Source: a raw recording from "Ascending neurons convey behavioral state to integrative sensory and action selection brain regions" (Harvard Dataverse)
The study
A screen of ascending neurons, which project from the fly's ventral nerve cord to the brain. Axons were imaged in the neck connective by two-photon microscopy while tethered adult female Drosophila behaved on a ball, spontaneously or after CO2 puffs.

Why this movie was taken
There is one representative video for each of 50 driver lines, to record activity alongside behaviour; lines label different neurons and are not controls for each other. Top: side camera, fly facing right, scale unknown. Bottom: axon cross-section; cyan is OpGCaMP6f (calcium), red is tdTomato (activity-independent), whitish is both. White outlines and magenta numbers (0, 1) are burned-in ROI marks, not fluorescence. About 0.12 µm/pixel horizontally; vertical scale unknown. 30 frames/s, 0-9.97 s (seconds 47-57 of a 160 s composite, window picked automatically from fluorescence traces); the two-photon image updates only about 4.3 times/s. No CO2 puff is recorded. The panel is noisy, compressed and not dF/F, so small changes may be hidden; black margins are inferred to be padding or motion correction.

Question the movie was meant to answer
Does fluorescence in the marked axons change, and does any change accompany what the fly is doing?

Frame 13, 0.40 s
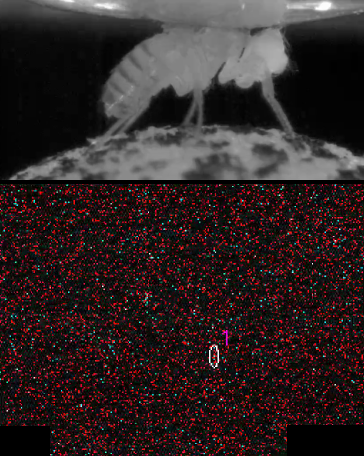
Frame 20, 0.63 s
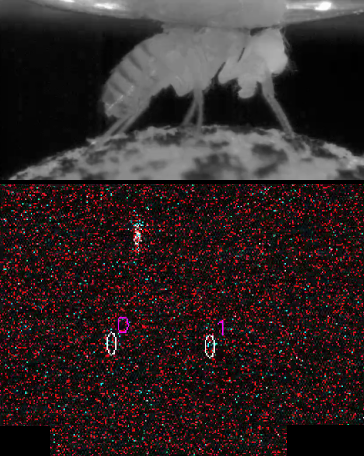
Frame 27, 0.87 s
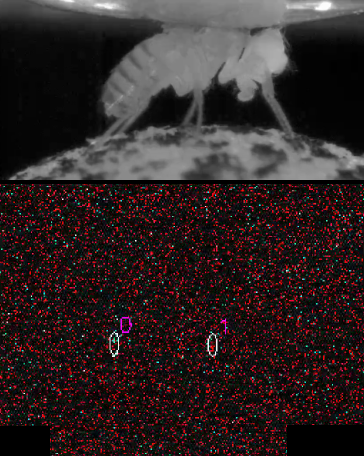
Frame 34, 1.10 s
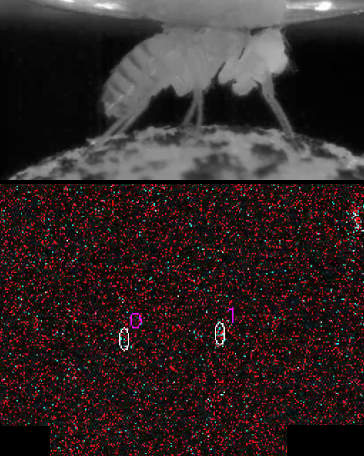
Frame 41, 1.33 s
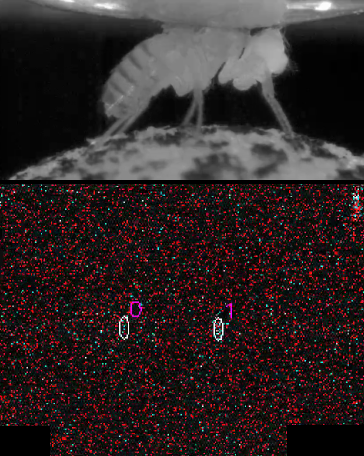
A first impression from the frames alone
Axon position follows the proboscis cycle reversibly, with the largest shift at extension onset. The notes treated the outline jumps as irregular. Taken together, they look systematic. At all three onsets (scans at 0.40, 1.80 and 3.20 s), axon 1's outline drops to nearly the same level, away from the side where the doubly labelled patches lie. It stays low or eases back while the proboscis is out, and returns during each retraction. Where axon 0 is outlined it follows a smaller version of the same course. By eye the excursion is roughly 10-30 display rows for axon 1 and 10-15 for axon 0. Axon 1's shift is at or near its largest when the mouthparts have only begun to lower, so it seems to follow muscle drive or its onset more than proboscis length. Inference: head or neck muscle pull, or a haemolymph pressure pulse from rostrum protraction, displaces and tilts the connective. In this fly the tissue may report proboscis motor drive mechanically, which could pass for calcium coding in fixed-ROI recordings.

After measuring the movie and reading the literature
Neck axons shift when the proboscis extends
In three of three mouthpart extensions by one resting fly, the imaged nerve fibres in its neck shifted the same way on the display, and after the two that could be followed they shifted back; this is most likely ordinary tissue motion, whose cause was not tested.

First, what could not be tested: the full recording, the timing of scans against the camera, more flies, and any manipulation of proboscis, neck or pressure. The cause is therefore inference, and the 'onset' claim is not established.

What is seen: in 3 of 3 extensions by one resting fly, axon 1's outline drops on the display, and in the 2 of 2 followed to retraction at rest it returns. It goes from about row 107 with the mouthparts in to 131-138 early in extension; axon 0 moves about half as far. Outlines come from a detection network, so fluorescence was checked with outline pixels masked: activity-independent tdTomato moves by 16 and 9 rows, and green agrees. Those tests treat scans as independent; the circular-shift test gives only p about 0.06.

The onset scan clearly exceeds the next in 1 of 3 extensions. Axon 1 instead shows a loop: at similar tip position it lies about 20 rows lower going out than coming back. Axon 0's masked fluorescence does not support the early part, being barely displaced at onset and largest late.

Mechanics is the simplest explanation. The retracted rostrum rests near the brain and is swung out by muscle 9 (PMC7316511), and the eye shifts by about a quarter of a camera pixel with each extension. Evidence against this is real. In SS38631, the one testable movie of four opened, axons move the same way by 14-16 rows, but start about 0.7 s before the mouthparts or eye visibly move, keep going lower as the proboscis partly withdraws, and ignore single cycles; its eye moves the opposite way on the image. A wider posture change fits that fly better. Walking moves the main movie's axons over a similar range, and ball and abdomen shift slightly during the quiet period.

Could processing have produced it? Averaging 8 scans per group, masking that moves with the outlines, compression and an excerpt chosen from fluorescence traces could bias the size. Projection is not involved, but an optical section can show out-of-plane motion as an in-plane shift. The same direction in two colours and two axons argues against outlines alone. Rows cannot be converted to micrometres.

Nearest opened paper: PMC6197219, which reports nerve-cord movement and vertical artefacts from walking; the source paper also treats axon motion as a known nuisance and tracks ROIs, with a ratio available. Only the association with proboscis extension, in one fly, was not found in print.

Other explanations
Probabilities overlap where causes can coexist. 
1. Outline jitter or detection error: about 5%. For: missing axon 0, single-scan jumps. Against: masked red and green fluorescence moves. 
2. Chance alignment or postural drift: about 15%. For: three cycles, p about 0.06, walking range as large; abdomen drifts and the ball shifts by 1-2 pixels around the second extension. Against: return after both extensions followed. 
3. Wider posture or neck-muscle change accompanying extension: about 35%. For: early, sustained shift in SS38631. Against: cycle-by-cycle return in the main movie. 
4. Haemolymph pressure pulse: no measurement; cannot be separated from 3 or from rostrum traction. 
5. Motor-drive or onset signal: about 7%. For: 1 of 3 onsets. Against: 2 of 3 onsets, axon 0 raw position largest late, eye shows no obvious lead. 
6. Registration artefact: unlikely; the axons are not held still and no warped margins are seen, unlike SS31480 and SS25451.

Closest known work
Nearest: PMC6197219 (opened, passages), same group; the nerve cord 'moves and deforms' during behaviour and coronal sections were used to overcome vertical movement artefacts from walking. Same structure and axis; walking rather than proboscis. 
PMC10076225 (opened, passages): behaviour-linked axon motion stated as a general problem; no proboscis-linked position found. 
PMC7316511 (opened, passages): rostrum near the brain when retracted, swung out by muscle 9, haustellum a separate joint; no connective imaging. 
PMC12214772 (opened, passages): abstract says brain motion confounds fluorescence; no proboscis passage found. 
PMC5315463 (not opened; abstract): motoneurons of proboscis extension. 
PMC9411199 (not opened; abstract): nerve-cord imaging devices. 
Left as new: only the association with proboscis extension in one fly, not found in six searches.

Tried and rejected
Lead over proboscis length: length r=0.64 near zero lag, velocity r=0.69 at -6 frames, with strong anticorrelations at other lags from periodicity; cannot be told apart. If each displayed scan belongs to the previous interval, the onset scans would fall before the tip moves (tip rows 85-87), so the timing claim depends on an unknown. Neck-patch registration was contaminated by the mouthparts and discarded. Cycle locking in SS38631 after detrending was weak, mostly negative, down to r=-0.51. Proboscis tracking failed after frame 107 because legs cross the region, so extensions during walking were not measured. Patches at the top edge come and go but were not tracked.

